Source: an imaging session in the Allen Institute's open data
# Five cells and a moving eye: familiar pictures in the upper layers of mouse visual cortex

For an hour a mouse watched eight pictures it knew well, and most of the 64 excitatory neurons recorded in its primary visual cortex hardly stirred. Five cells produced about two thirds of the activity. Even they seemed fickle: a cell could answer a picture strongly several times running, then ignore the same picture a second later.

Part of that fickleness came from the eye. A shift of a few degrees could switch a cell on or off. Because this mouse held its eye in one place when running and another when resting, eye position also disguised what running did to the cells. Many of the quiet majority could respond. Some fired just after eye movements, and two that had been silent all hour answered a film on every showing.

## The circuit and the experiment

The cells lay 175 µm deep, in layer 2/3 of primary visual cortex (V1), within a patch about 400 by 350 µm. Excitatory neurons here combine input from layer 4, from their neighbours and from other areas, and send the result to higher visual cortex. Each has a receptive field, a region of the retina in which the right pattern drives it. Strong local inhibition keeps their firing sparse.

The mouse, a 95-day-old female, was head-fixed on a running disc. A photograph flashed for 250 ms every 750 ms, and she earned water by licking when it changed to another. Occasionally a flash was omitted. Five minutes of grey screen came before and after this task, and ten showings of a 30-second film ended the session. She had seen the eight pictures in 14 earlier sessions. She caught 134 of 254 changes, licked at 9 of 36 sham changes, and often licked too early. She ran during half of the flashes, and twice stopped working for several minutes.

The cells expressed the calcium indicator GCaMP6f. Cells that never lit up were likely to be overlooked, and a few of the 64 may be dendrites. A "transient" here is a sudden rise in fluorescence of at least five times the noise, a threshold of about 26% in a typical cell. Transients probably mark bursts, since imaging of this kind misses most single spikes (Huang et al., 2021, eLife). "Silent" therefore means without detectable bursts. Eye positions are in approximate degrees from the eye's median position, based on an assumed eye size.

## 1. The pictures and the film drive largely different cells

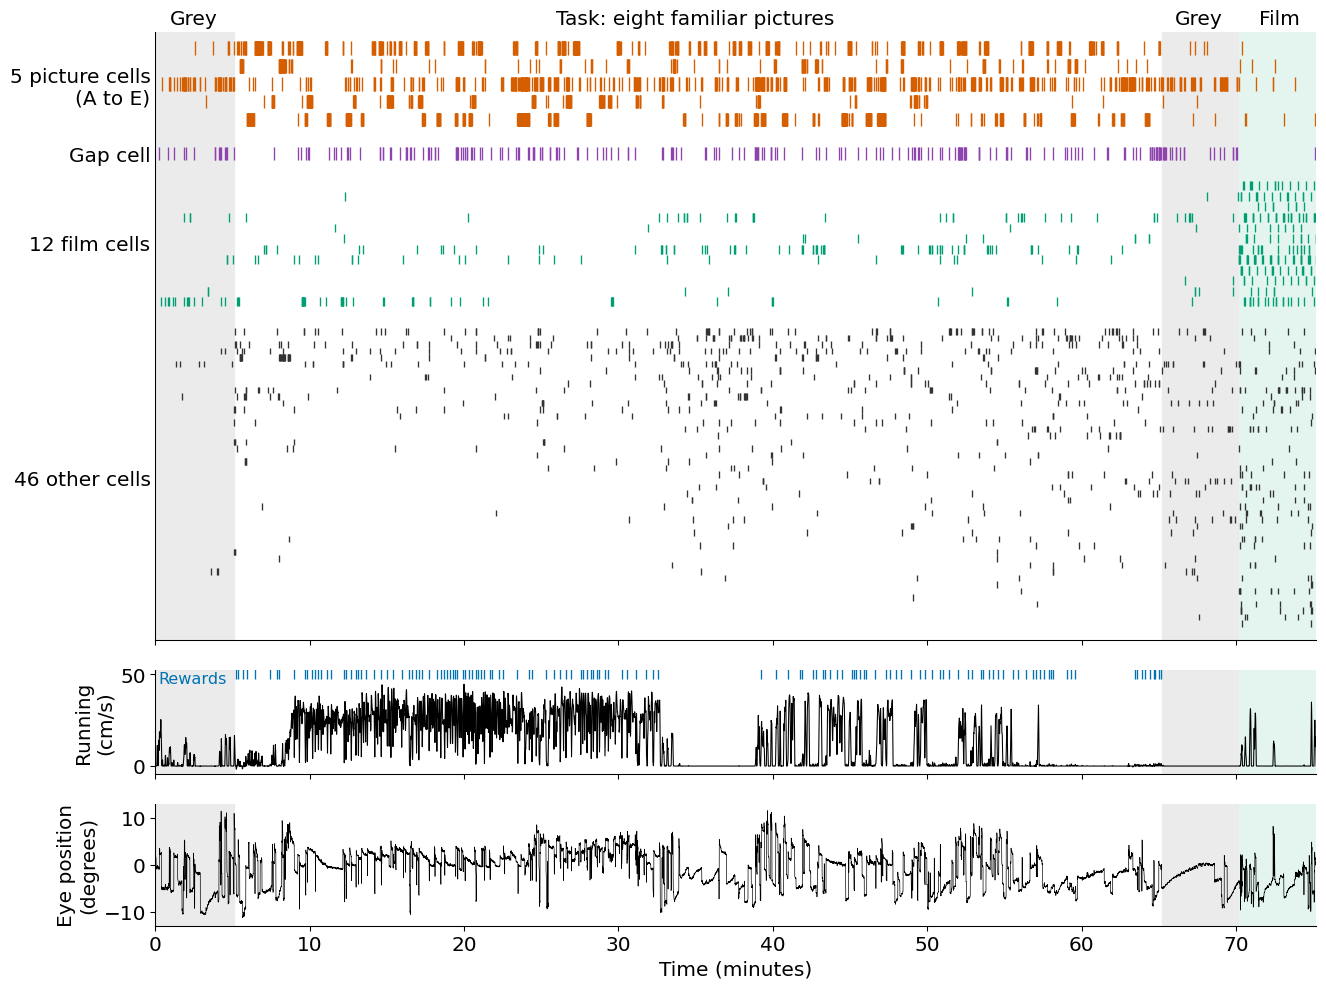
Each tick above is one transient. The median cell produced nine in the whole task hour, and seven cells produced none. On 52% of flashes no recorded cell fired at all. Twenty cells had a detectable picture preference, but only five answered any picture on more than a fifth of its flashes. These five picture cells, called A to E, supplied 65% of the 3,210 transients in the task.

They answered their best picture on 22 to 83% of flashes, starting within 150 ms of its onset. B, D and E fired on fewer than 1% of flashes of the other pictures. C was the least selective and also fired on the blank screen. Between them the five favoured only four of the eight pictures. Their transients identified the picture on 41% of held-out flashes, where chance is 12.5%. Adding the other 59 cells raised this only to 44%.

The film recruited a different set. Twelve cells fired at the same moment of it on at least five of ten showings, and none was a picture cell. Five of the twelve had produced at most one transient during the task. Two that had produced none answered all ten showings.

Leaving aside the picture cells and one "gap cell" described later, the 58 quiet cells rose from 0.27 transients per cell per minute in the task to 1.22 in the film. The jump was too abrupt for slow drift, because the rate was 0.30 on the grey screen immediately beforehand. Nor was running needed: the rate was 1.10 during the film while the mouse stood still. The picture cells meanwhile almost stopped, so the average over all 64 rose only from 0.8 to 1.1.

The simplest explanation is narrow selectivity. Eight photographs offer a receptive field few patterns, whereas a film offers many, and adds motion. Familiar pictures are also known to evoke weaker, sparser responses than new ones in this task (Garrett et al., 2020, eLife). This session had no new pictures, so it cannot say how much of the silence was learned.

## 2. A few degrees of eye position switch cells on and off

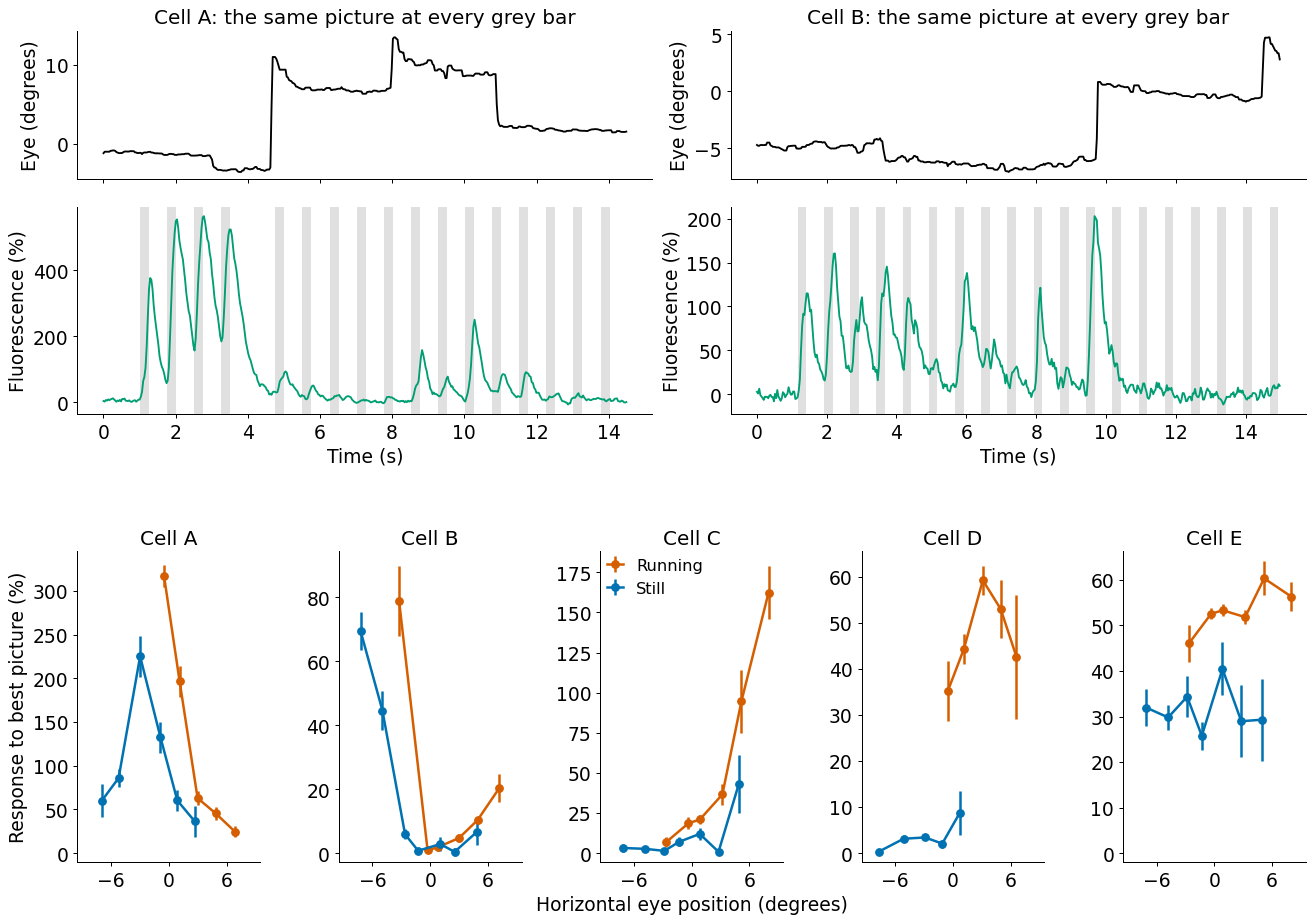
The eye made 442 rapid movements, or saccades, during the task, with a median size of about 5°. Its usual range was 12° horizontally and under 3° vertically. The upper panels show two selected episodes in which the picture stayed the same, the eye jumped by about 14° or 7°, and a strong response collapsed. The lower panels show average responses across the hour.

Cells A to D each had a favoured position. Cell A brightened by 215% on average with the eye between −4° and centre, but by only 50% with the eye beyond +2°. Cell B answered 76% of flashes with the eye beyond −4°, and 4% with the eye within 2° of centre. Cell C preferred the opposite side, answering 78% of flashes beyond +4° and 11% beyond −2°.

Eye position predicted 20%, 46% and 33% of the flash-to-flash variance of A, B and C in held-out stretches. Running and pupil size together predicted none, 14% and 15%. Brain movement and time in the session each predicted 7% or less. In D, running and pupil did somewhat better than eye position (45% against 37%), and the two were hard to separate.

The effect appeared from one flash to the next. When the eye shifted while picture and running state stayed the same, the responses of A to D changed as their position preferences predicted, with correlations of about 0.5 to 0.8. With the eye steady, successive responses of A and B resembled each other closely (correlations of about 0.7). Across an eye shift that resemblance vanished, so their streaks of strong or weak responses lasted only while the eye stayed put. D's streaks outlasted eye shifts (0.6), as expected of a cell that follows running.

The probable mechanism is that a saccade slides the picture across the receptive field, bringing an effective feature into register or carrying it away. Receptive fields were not mapped, so an internal eye-position signal is not excluded.

Cell E was the exception. Eye position predicted almost none of its variance, and during running it answered 334 of 335 flashes of its picture over an eye range of about 11°. It may pool inputs across positions, as a classical complex cell does, or its feature may simply extend across the picture.

## 3. Running strengthens picture cells, but the eye distorts the effect

During running the eye sat about 5.5° from its resting position. That carried it towards the positions favoured by C and D, and away from those favoured by A and B.

Taken at face value, running had wildly different effects on the five cells. At matched eye positions all five responded more during running. Cell A seemed indifferent to running, yet its response was 2.3 times larger. Cell B seemed suppressed to about a third, yet its response was 2.4 times larger. An apparent sevenfold boost in C shrank to about 2.5, and a 17-fold boost in D to between 5 and 10. Cell E, which ignored eye position, gained 1.7-fold either way.

The gains of A, C, D and E had 95% confidence intervals above one, though their sizes are rough because the position curves are steep. B's gain is doubtful. Only about ten running flashes fell on its favoured side, mostly just after a saccade, when B responded about twice as strongly anyway. Allowing for this, for repetition and for time in the session left a gain of 1.7, within chance.

Running made some responses far more dependable. D answered 77% of flashes during running and 2% at rest. E went from near-perfect during running to 58% at rest, and its variability relative to its mean tripled. The mouse ran most in the first half of the session, but both cells kept their preference for running later, when running and rest alternated.

Greater gain and reliability during locomotion are well known (Christensen and Pillow, 2022, Nature Communications). Neuromodulation and a changed balance of inhibition are the likely causes, though the interneuron circuit is disputed (Pakan et al., 2016, eLife). What this session adds is that a cell can seem suppressed by running merely because the eye has moved.

## 4. Repetition weakens some cells and spares the strongest

A change of picture could be signalled by cells that respond strongly at first and then tire. D and E behaved this way. With eye position and running state matched, their responses to the third through ninth flashes were 44% and 31% smaller than to the first. The loss developed over the first few flashes. B declined by 39%, on weaker evidence.

Cell A, which had the largest responses, showed no reliable decline: its later responses were 18% larger, within chance. C started from almost nothing and at least tripled, again on marginal evidence. Omitting a flash gave cells an extra 750 ms to recover, but only E showed a sign of it, gaining about 20% across 17 omissions.

Depression of the synapses carrying each picture could explain the declining cells. Whatever the mechanism, it differs among neighbours. Some cells emphasise that their picture has just arrived, while A goes on reporting that its picture is there.

## 5. Quiet cells fire after saccades

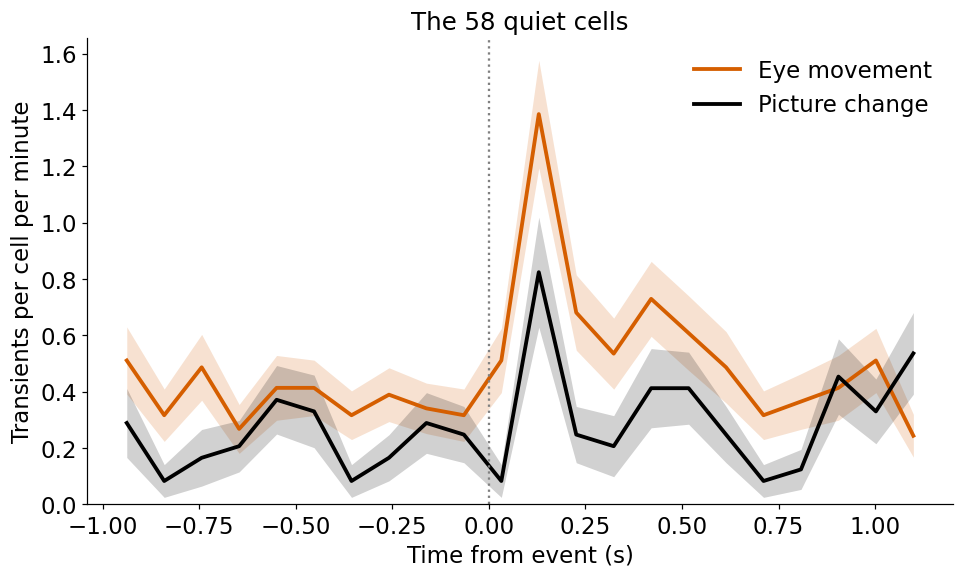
In the 0.3 seconds after a saccade, the 58 quiet cells together produced 0.25 transients on average. At the same point in nearby flash cycles they produced 0.07. A change of picture, the event the mouse was trained to report, was followed by 0.11. Activity peaked about 130 ms after the saccade, and 32 different cells contributed, although most saccades evoked nothing detectable.

Saccades often came near licking, but licking was not the cause. Lick bouts without a saccade, and jolts of the brain without a saccade, were each followed by only about 0.05 transients.

Saccades across a visible picture were followed by more transients than those in the grey gap (0.34 against 0.19), but both were three to four times their baselines. Motion of the picture therefore cannot be the whole explanation, although the screen's edges still swept across the retina. V1 is known to receive a non-visual saccade signal from the pulvinar nucleus of the thalamus (Miura and Scanziani, 2022, Nature), which is a plausible source. Saccades in head-fixed mice can also accompany attempted head turns (Zahler et al., 2021, eLife), which were not measured here.

The quiet cells seemed to favour rest, with 0.34 transients per cell per minute against 0.18 during running. But the mouse ran mostly early, and these cells grew more active as the session wore on, tripling their rate between the first grey screen and the second. With time and eye position allowed for, their rate during running was 1.05 times that at rest (95% interval 0.7 to 1.6). Running had no detectable effect of its own on them.

## 6. Two neighbours mark the start and end of one picture

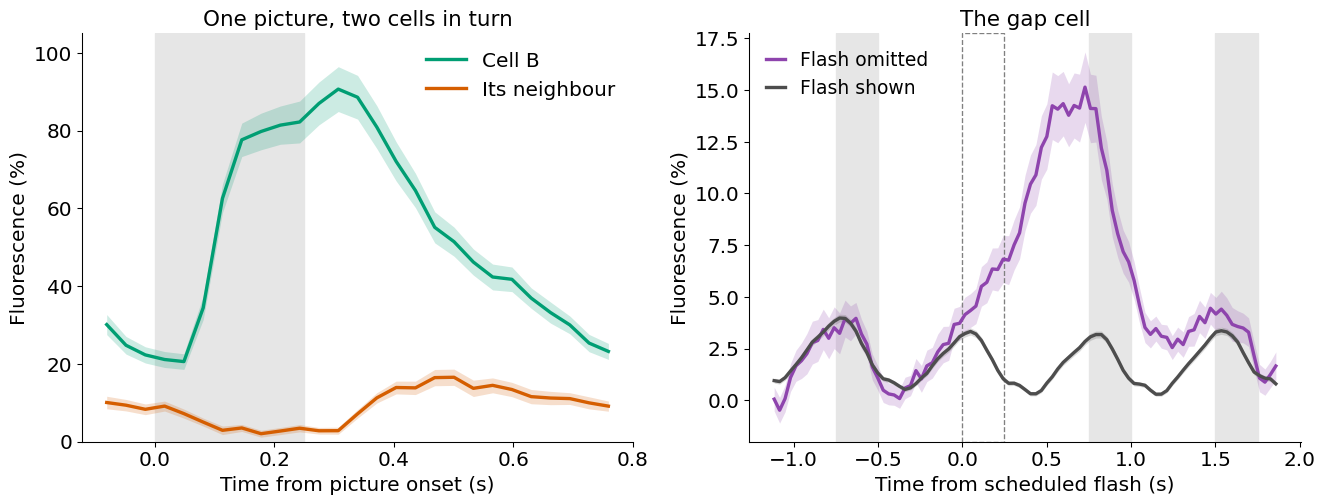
Most cells shared little detectable activity, although cells this quiet offer little to correlate. Once each cell's average response to each picture was set aside, the mean correlation between cells was 0.013, and only a handful of 2,016 pairs exceeded 0.2. Three or more quiet cells fired in the same flash cycle just 26 times. That was several times more than expected by chance, but 16 of the 26 fell close to a saccade, compared with 16% of all flashes.

One pair stood out, shown on the left with the eye on its favoured side. A cell 28 µm from B produced 48 transients in the task, every one in a flash cycle of B's picture. B began to respond about 80 ms after the picture appeared. Its neighbour began at about 340 ms, some 90 ms after the picture disappeared. The delay shows that these are separate signals, rather than one cell's light spilling onto another.

B had fired in the same cycle for 39 of the neighbour's 48 transients, whereas their shared taste in eye position would predict about half. Their response sizes correlated at 0.56, and still at about 0.5 after allowing for measured eye position.

One guess is that the two cells view the same part of the picture with opposite preferences for light and dark. The picture's arrival would then excite one, and the return to grey would excite the other. The delay is too long for simple direct excitation by B, and the recording does not show whether they are connected.

## 7. One cell fires when the pictures stay away

Among the excitatory cells, one ran against the rhythm of the flashes, as shown on the right of the figure above. Its activity climbed during each grey gap and fell once the next picture arrived. When a flash was omitted, the climb continued until the following picture cut it off.

This gap cell produced a transient on 28% of 165 omissions, against 3% of ordinary flash cycles. It was the only one of the 64 with a clear omission response. The response was not tied to one picture, survived without licks or saccades, and was nearly three times larger during running. The film almost silenced the cell: it fired once in five minutes, after 20 transients in the preceding five minutes of grey.

Such ramps are typical of VIP interneurons, a class of inhibitory cell, in mice viewing familiar pictures. They are rare in excitatory cells (Garrett et al., 2020). The cell might be signalling that a picture is overdue, and it did fire several times faster during omissions than on prolonged grey. But its ramp had begun before the missing flash was due, and both pictures and film suppressed it. Rebound from visual inhibition is the more economical explanation. Similar ramps occur in the higher visual cortex of untrained mice and have been attributed to recovery from the previous stimulus (Huang et al., 2026, Science Advances).

## 8. A strong response did not guarantee a report

Cell A fired on 30 of the 31 changes to its picture. The mouse reported only five of them, her worst score for any picture. B's picture, by contrast, was her best, at 24 of 31. Two pictures that no recorded cell answered on more than 5% of flashes were reported on 23 of 32 and 21 of 32 changes. None of A, B, D or E responded reliably differently on hits and misses, although there were few trials to compare.

Vision also carried on when the mouse stopped working. During two lapses totalling about ten minutes she missed all 56 changes, whereas she caught 68% at other times. A's response averaged about 100% both in the lapses and during other rest, and E's about 30%. B responded less, but the eye was seldom on its favoured side. When it was, B answered 17 of 23 flashes, its usual rate.

A few dozen cells viewing one part of the screen are a tiny sample of what the mouse could use, so this does not show that V1 is irrelevant to her choices. It does show that individual layer 2/3 cells can signal a picture strongly while the mouse fails to report it.

## What this patch suggests

These findings come from one plane in one mouse, and several rest on single cells. They show what such neurons can do, rather than how common each type is. After 14 sessions with the same pictures, at least three of the five most active cells still depended on where the eye pointed, probably because that set where the picture fell on the retina. The set of cells representing a picture could change with a saccade, and running tended to amplify those the eye had brought into play. Recognising that the picture is still the same presumably falls to tolerant cells like E, or to later areas that pool many cells like A, B and C.

